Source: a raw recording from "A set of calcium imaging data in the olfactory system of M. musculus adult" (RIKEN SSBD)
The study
Two-photon GCaMP imaging of the living adult mouse olfactory system (sensory neuron cell bodies, their axon terminals in glomeruli, and mitral/tufted cells) compares activity during nasal airflow and during odors at several dilutions.

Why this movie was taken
It is one trial of many, not chosen for what it shows. The mouse is tracheotomized, with artificial sniffing, one cycle per 0.6 s (inferred). GCaMP3 (brighter when calcium rises) reports mitral/tufted cells, probably their dendrites in glomeruli (inferred). Odor: octylamine 1:100 (inferred from the file label), for 12 s; onset was not recorded and is put at about 55 s by inference from sampled trials of the series. Both panels show the same 509 x 24 µm strip. Top: fluorescence, fixed contrast, lightly smoothed. Bottom: dF/F against the 48-53 s mean, 4 µm blur: black no change, red +30%, yellow +80%, white +150% or more, blue -25%, cyan -50%. There are 264 frames, 0.106 s apart, each the mean of 3 scans, covering 48.0-75.9 s of an 81 s recording. Motion and bleaching are not corrected; detector offset is not subtracted.

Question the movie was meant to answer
Does fluorescence in this strip change around the odor period or with the sniff cycle, and if so where and when?

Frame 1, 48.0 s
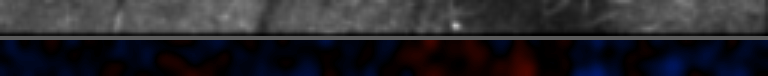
Mitral and tufted cells, the output neurons of the olfactory bulb, each send a primary dendrite into a glomerulus, where it branches into a tuft. There, axons of sensory neurons sharing one odorant receptor release glutamate onto the tuft, while periglomerular and short-axon cells shape that input by inhibition. Depolarization lets calcium into the dendrites, and GCaMP3 brightens, with a lag that blurs fast spiking. The strip probably crosses several glomeruli: the broad, finely textured fluorescence fits dense dendritic neuropil, separated by narrow dark gaps that may be vessels or glomerular borders. A dimmer zone contains thin, curved processes, probably individual dendrites, and a compact bright spot of uncertain identity.

Because the mouse breathes through a tracheotomy, nasal airflow is set by the artificial sniff. In other work airflow alone can drive sensory neurons mechanically, so sniff-locked calcium could appear before any odor. Octylamine, an amine, should then recruit only glomeruli whose receptors bind it, and may suppress others through inhibition.

For now the network is in its pre-odor state. Weak rises around the dim zone and weak falls elsewhere stay small, and where resting fluorescence is low, noise inflates dF/F. One frame cannot separate sniff-driven activity from noise or slight movement.

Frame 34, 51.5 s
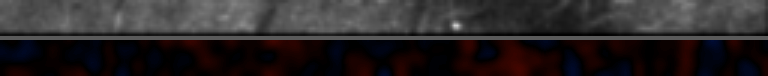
The mitral and tufted cell network remains near its resting calcium level, but one part of it is already following the airflow. In the textured neuropil beyond the dim zone, GCaMP3 rises and falls by about 2% around its mean every 0.6 s, the period of the artificial sniff, over roughly six cycles. The neuropil past the dark gap shows no such rhythm, and the dim zone at most a trace. Air without added octylamine therefore seems to reach these dendrites, probably through sensory axons stimulated mechanically or by background odor; sniff-locked calcium before odor is also reported in other mice (PMC7378796).

Otherwise the changes are small and reversible. The weak rise around the dim zone at the start became a weak fall by 49.2 s and was weakly positive again by 51.5 s, so it was not sustained activation of those dendrites. Because the baseline average includes this period, slight early falls need not mean inhibition. The compact bright spot and curved processes keep their brightness and place, which argues against large tissue movement.

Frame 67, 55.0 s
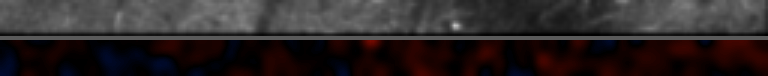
The mitral and tufted cells are still near resting calcium, and no glomerulus has separated from its neighbours in mean level. A weak, patchy rise across much of the strip at 52.0 s gave way to a weak fall by 52.7 s, most evident around the dim dendrite zone, and a weak rise returned at 55.0 s, strongest from the dim zone into the neuropil beyond it. These swings are only a few percent and not sustained.

The steadier signal is rhythmic. In the neuropil beyond the dim zone, GCaMP3 keeps rising and falling by about 2% every 0.6 s at an unchanged phase, so those dendrites probably receive a small input with each sniff even without added odor. The rise there at 55.0 s falls at the expected crest of that rhythm. The other neuropil lacks it, so the rhythm is regional and neither a strip-wide light change nor sideways movement explains it, although a local focus shift with each sniff is not excluded.

The last rise falls at the inferred odor onset but is no larger than earlier ones. It is therefore not yet an octylamine response, which would probably have to persist and respect glomerular borders.

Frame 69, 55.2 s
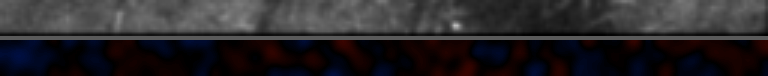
The mitral and tufted cells show no octylamine response yet. The weak rise from the dim dendrite zone into the neuropil beyond it did not last: by 55.1 s patches around that zone were slightly below baseline, and by 55.2 s small rises and falls were mixed along the strip. Only the neuropil at the far end stayed weakly positive a little longer, while the opposite end dipped slightly.

The two parts of that rise probably have different causes. Around the dim zone it reversed in about 0.1 s, faster than GCaMP3, whose decay in other cells takes roughly 0.2 s (PMC4630588), so it was probably detection noise or slight movement. In the neuropil beyond, it faded more gradually, at the point in the 0.6 s cycle where the small sniff-locked signal has been falling all along.

Silence now does not mean these glomeruli are insensitive to octylamine. The onset time is inferred, and odor must still be drawn in by a sniff, bind receptors and drive transmission before dendritic calcium builds up.

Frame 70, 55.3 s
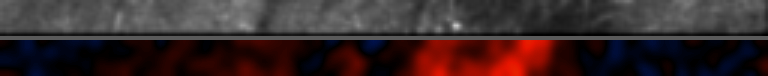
Mitral and tufted cell dendrites in one stretch of the strip have abruptly taken up calcium, the first change here to stand well clear of the flicker. Within about 0.1 s, GCaMP3 rose by roughly 15-20%, reaching about +30% at its brightest, across some 90 µm, from the neuropil edge through the compact bright spot into much of the dim zone. That width suits a single mouse glomerulus, which typically measures under 100 µm (PMC12686850), so resting brightness probably does not mark its border.

A near-simultaneous rise across the patch suggests a synchronous volley from sensory axons, perhaps amplified by coupling among tufts sharing the glomerulus. Its timing fits the first sniff carrying octylamine, though onset is inferred. The bright spot stays in place while neuropil at both ends remains near or slightly below baseline, arguing against sideways movement or a light change.

Neuropil on the bright-spot side, toward that end, rises only weakly, within earlier fluctuations. Persistence or repetition with later sniffs would strengthen the odor interpretation.

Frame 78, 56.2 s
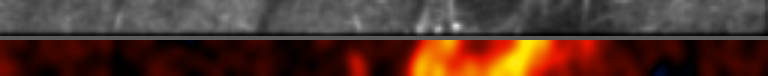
The responding mitral and tufted cell dendrites keep accumulating calcium, so this is sustained activation rather than flicker. After the abrupt start, GCaMP3 climbs in steps, reaching roughly +80-90% along a curved band by 56.1 s and holding near that at 56.2 s. The first rise levels off at about 55.5 s, pauses near 55.7 s, and a second begins by 55.9 s, about one 0.6 s sniff after the first, as expected if each sniff delivers a pulse of octylamine and GCaMP3 sums them.

The response has fine structure: it follows the curved processes and brightens the small spots beside the compact one, while the dark area they enclose rises much less. Low resting fluorescence alone therefore cannot explain the large dF/F. The enclosed area may be a vessel, a cell body or tissue with few labelled dendrites.

The neuropil-side border stays sharp, as expected at a glomerular edge. Beyond it, a thin process is elevated by about 15%, perhaps a dendrite of its own. On the opposite side a weaker rise extends past the band. Neuropil past the dark gap also steps up, by only about 5%, just beyond its earlier flicker; scattered light or weak input could cause that.

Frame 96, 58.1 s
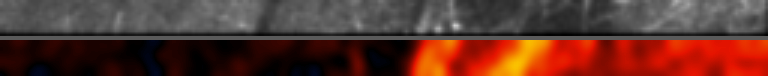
A second population of mitral and tufted cell dendrites has joined the response, about 2 s after the first. The textured neuropil beyond the dim zone, near baseline at 56.2 s, rises weakly by 57.1 s and to about +20% at 57.5 s, partly subsides by 57.8 s, then reaches about +27% at 58.1 s. It probably belongs to another glomerulus, whose sensory neurons may need more octylamine or several sniffs to drive its tufts; slow release from inhibition could also delay it.

The first dendrites now follow the sniff. After peaking at 56.7 s they ease from sniff to sniff, with crests near 56.7, 57.3 and 58.0 s and troughs between them, a ripple of about 10% peak to trough at the 0.6 s sniff period. Each sniff therefore seems to bring fresh input, and receptor adaptation or inhibition probably trims it. The second population keeps the same period but crests almost 0.2 s later, so one shared movement or light change does not easily explain both; slower receptors or slower synaptic recruitment could.

Neuropil on the bright-spot side stays within about +5%, apart from the thin process, and the spots hold their place.

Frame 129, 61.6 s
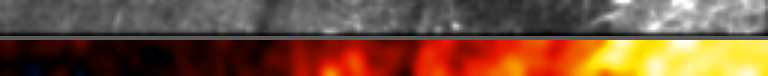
The second group of mitral and tufted cell dendrites now dominates the response, while the first slowly declines. In the second, GCaMP3 climbs from about +25-30% at 58.1 s to about +100%, approaching +130% in places by 61.6 s, with only a small sniff ripple on the climb. The same branching processes brighten in place, which favours calcium entry over a focus shift. A climb over several sniff cycles suggests that octylamine is accumulating in the mucus, or that input and slow indicator signals are summing.

The first group eases to about +30-45%, still rippling by about 8% peak to trough with each 0.6 s sniff, so it keeps receiving input while its response shrinks, probably through receptor adaptation or inhibition. Lateral inhibition from the second group could contribute, but the decline began before its strong rise.

The bright-spot-side neuropil is now being recruited. The thin process there, elevated by about 15% since the odor response began, climbs further from 58.6 s, a second small focus joins it, and a weaker increase surrounds them by 60.9-61.6 s. This may be a third glomerulus with weaker or later input. Neuropil past the dark gap stays within about 5% of baseline, so recruitment remains selective.

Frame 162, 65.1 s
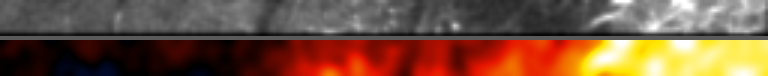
The octylamine response has settled into a plateau, with calcium entry and removal now roughly balanced in the strongest group of mitral and tufted cell dendrites. In the second group, the steep climb ends by about 62.2 s. GCaMP3 then holds near or above +100%, and only some border branches brighten further, reaching about +150%. Steady sensory input limited by inhibition could produce this, but partial saturation of GCaMP3 could also hide a further rise.

The first group has almost stopped declining and holds near +35-40% along its brightest band and +20-30% beside the bright spot, so its adaptation is incomplete. The bright-spot-side neuropil fills in around its two foci, peaks near +35% at about 63.7 s and has already eased to about +27% by 65.1 s. A narrow, weakly responding seam persists between it and the first group, supporting separate glomeruli.

The plateau is not smooth. The first and second groups both rise and fall by about 5-7% with each 0.6 s sniff, the second still cresting later, so transmitter release probably remains pulsed by the sniff and GCaMP3 only partly averages it. Neuropil past the dark gap remains near baseline, so prolonged odor has not recruited every glomerulus.

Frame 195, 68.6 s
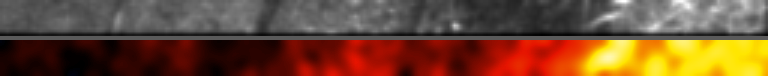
The responding mitral and tufted cell dendrites lose part of their calcium in a distinct step close to the inferred end of octylamine. In the second group, GCaMP3 holds near +105% until about 66.5 s, falls to about +82% by 67.8 s, then stays near that level to 68.6 s; the border branch drops less and later and stays brightest. The bright-spot-side neuropil falls over the same interval from about +25% to +12-15%, then fluctuates near +15-20%. The first group slips only slightly, to about +25-30%.

A shared fall at about 67 s fits the odor valve closing and the main supply of octylamine stopping. The fall is incomplete, however, and GCaMP3's decay alone would not hold the remaining signal for more than about a second. Odorant lingering in the mucus or tubing probably sustains part of the input; persistent network excitation could do the same.

The bright-spot-side neuropil also pulses with the 0.6 s sniff, by about 5% peak to trough, so some drive still arrives through the nose. Neuropil past the dark gap stays near baseline, which argues against bleaching or a strip-wide light change as the cause of the fall.

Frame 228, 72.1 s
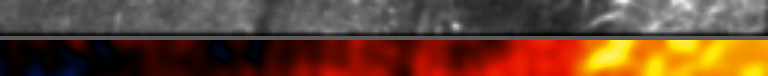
Mitral and tufted cell dendrites are still being driven, about 5 s after octylamine should have ended by inference, and the drive comes with the sniff. The bright-spot-side neuropil now pulses clearly every 0.6 s, cresting near +20% and falling to about +10%, with crests near 69.1, 69.7, 70.3, 71.0, 71.6 and 72.1 s that slowly shrink. It showed no clear rhythm before the odor, so octylamine retained in mucus or tubing and drawn over the receptors with each sniff is the likeliest source; excitation persisting within the glomerulus alone would not easily produce this timing.

In the second group, GCaMP3 holds near +80% until about 70.3 s, then eases toward +70%, first at the strip's end, while the border branch stays near or above +100%. With no fast fall, indicator decay alone is an unlikely explanation. The dim zone beside the second group stays near +30%; scattered light from that bright neighbour may contribute.

Neuropil past the dark gap shows weak, shifting patches slightly below baseline, but on average it stays within a few percent above it, so these patches are flicker rather than evidence of inhibition.

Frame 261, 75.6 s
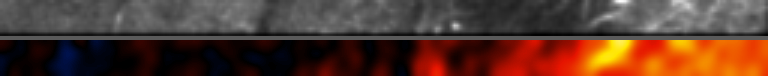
Octylamine-driven activity is fading group by group, and the weakest responders are the first to approach rest. The bright-spot-side neuropil still pulses with the sniff, cresting near +14% until 73.9 s, then only about +5-7% by 75.1 s. The second group of mitral and tufted cell dendrites declines through the whole interval in a staircase: GCaMP3 crests near 72.6, 73.2, 73.9, 74.4, 75.0 and 75.6 s, with troughs about 10% lower, while its level falls from about +65-70% to +40-50%. A brightening at 73.2 s is one of these crests. The border branch follows the decline but stays near +80%. The first group changes little, at about +15-25%.

This order fits odorant slowly leaving the mucus: weakly driven axons would drop below threshold while sensitive receptors still respond. Each sniff still adds calcium to the second group, so its slow decline is unlikely to be clearance of calcium alone. The ripple is larger than it was before the odor, perhaps because some octylamine remains or because GCaMP3 is now further from saturation. More than 8 s after the inferred offset, recovery is incomplete, though the offset itself remains uncertain.

Neuropil past the dark gap drifts from about +3% to baseline by 75.6 s, which gives no sign of steady inhibition.

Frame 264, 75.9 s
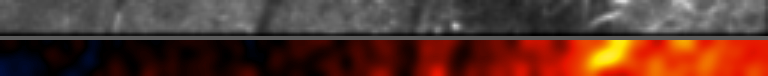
The second group of mitral and tufted cell dendrites is still shedding calcium as the movie ends, and its last visible change is the falling half of one sniff cycle. Over 0.3 s, GCaMP3 eases from roughly +50% to +40%, most toward the strip's end, while the border branch stays near +80-90%. That branch may receive stronger input, clear calcium more slowly or start from lower resting fluorescence. A fall of this size has followed each recent crest, so this step does not by itself show faster recovery.

The first group is unchanged, near +15-20%. The bright-spot-side neuropil turns weakly positive again, to about +7%, in time with the sniff, so its return to rest is not complete.

Recovery lies beyond the movie. Overall, the dendrites show selective, staggered activation near the inferred octylamine onset, a step down near its inferred end and a slow decay afterward, with sniff-locked ripples in each responding group. The glomerular borders remain inferred.

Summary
Mitral and tufted cells spread dendritic tufts in glomeruli, where olfactory sensory axons excite them and local inhibition shapes the response. Calcium entering active dendrites brightens GCaMP3. From 48.0 to 55.2 s these dendrites stayed near rest, apart from small flicker and a 2% ripple at the 0.6 s sniff period in the neuropil beyond the dim zone. At 55.3 s a first group, around the compact bright spot and dim zone, took up calcium within about 0.1 s, peaked near 56.7 s at roughly +80-90% along its brightest band, then declined to near +35% there by 65 s, probably through adaptation or inhibition.

A second group, in the neuropil beyond the dim zone, rose clearly from 57.4 s and climbed to a plateau above +100% by about 62 s. Bright-spot-side neuropil held one thin process that rose with the first group; the rest joined weakly from 58.6 s and peaked near +35% at 63.7 s. Neuropil past the dark gap rose only about 3-5%. Near 67 s the second group stepped down to about +82%, then declined slowly; at 75.9 s it remained near +40%, with one border branch near +80-90%. The groups are probably separate glomeruli, though their borders are inferred.

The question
Yes, to both parts. Fluorescence clearly changes around the odor period: 55.2 s shows rest, 55.3 s the first group's onset, 58.1 s both main groups active, 68.6 s the level after the step down and 75.9 s incomplete recovery. The change is regional and structures brighten in place, so bleaching, a strip-wide light change or sideways movement cannot explain it. Three further octylamine trials of this field show the same groups, so octylamine is the likely cause, but odor timing is inferred and no odor-free control was available.

Fluorescence also follows the sniff cycle. The second group ripples at 0.6 s before the odor and strongest after it; the first group ripples by up to 10% peak to trough from 55.6 to about 67 s; bright-spot-side neuropil pulses clearly from about 68 s. The rhythm recurs in the further trials, lateral movement shows none, and neuropil past the dark gap shows at most a trace. The sniff itself was not recorded, and a local focus shift is not excluded.

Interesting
1. The dendrite groups follow different time courses: one starts abruptly and declines, while its neighbour starts about 2 s later and climbs for seconds. In the higher-numbered trials the second group was half-risen 1-2 s later than here, while the first began at nearly the same time. Receptor affinity, adaptation or inhibition could set these courses. I am confident of the difference, not its cause. Repeating dilutions while imaging sensory axon terminals, then blocking GABA receptors locally, would separate input from circuit effects.

2. The second group stays active more than 8 s after the inferred offset, despite a step down near 67 s that recurs in the further trials. The remaining activity pulses with the sniff, which favours octylamine lingering in mucus or tubing over excitation persisting within the glomerulus alone. Its relation to offset is uncertain. A photoionization detector would time the odor, and axon-terminal imaging would show whether input persists.

3. The second group crests 0.15-0.2 s after the first within each sniff, in all four trials. The first group's odor onset also shifts with its sniff phase from trial to trial, as expected if the first odor-bearing sniff triggers it. In other mice, mitral and tufted cells differ in latency after inhalation, partly through their sensory input (PMC6597857). I am confident of the lag, not whether receptors or bulb circuits set it. Recording the nasal airflow and comparing axon terminals with dendrites would test this.

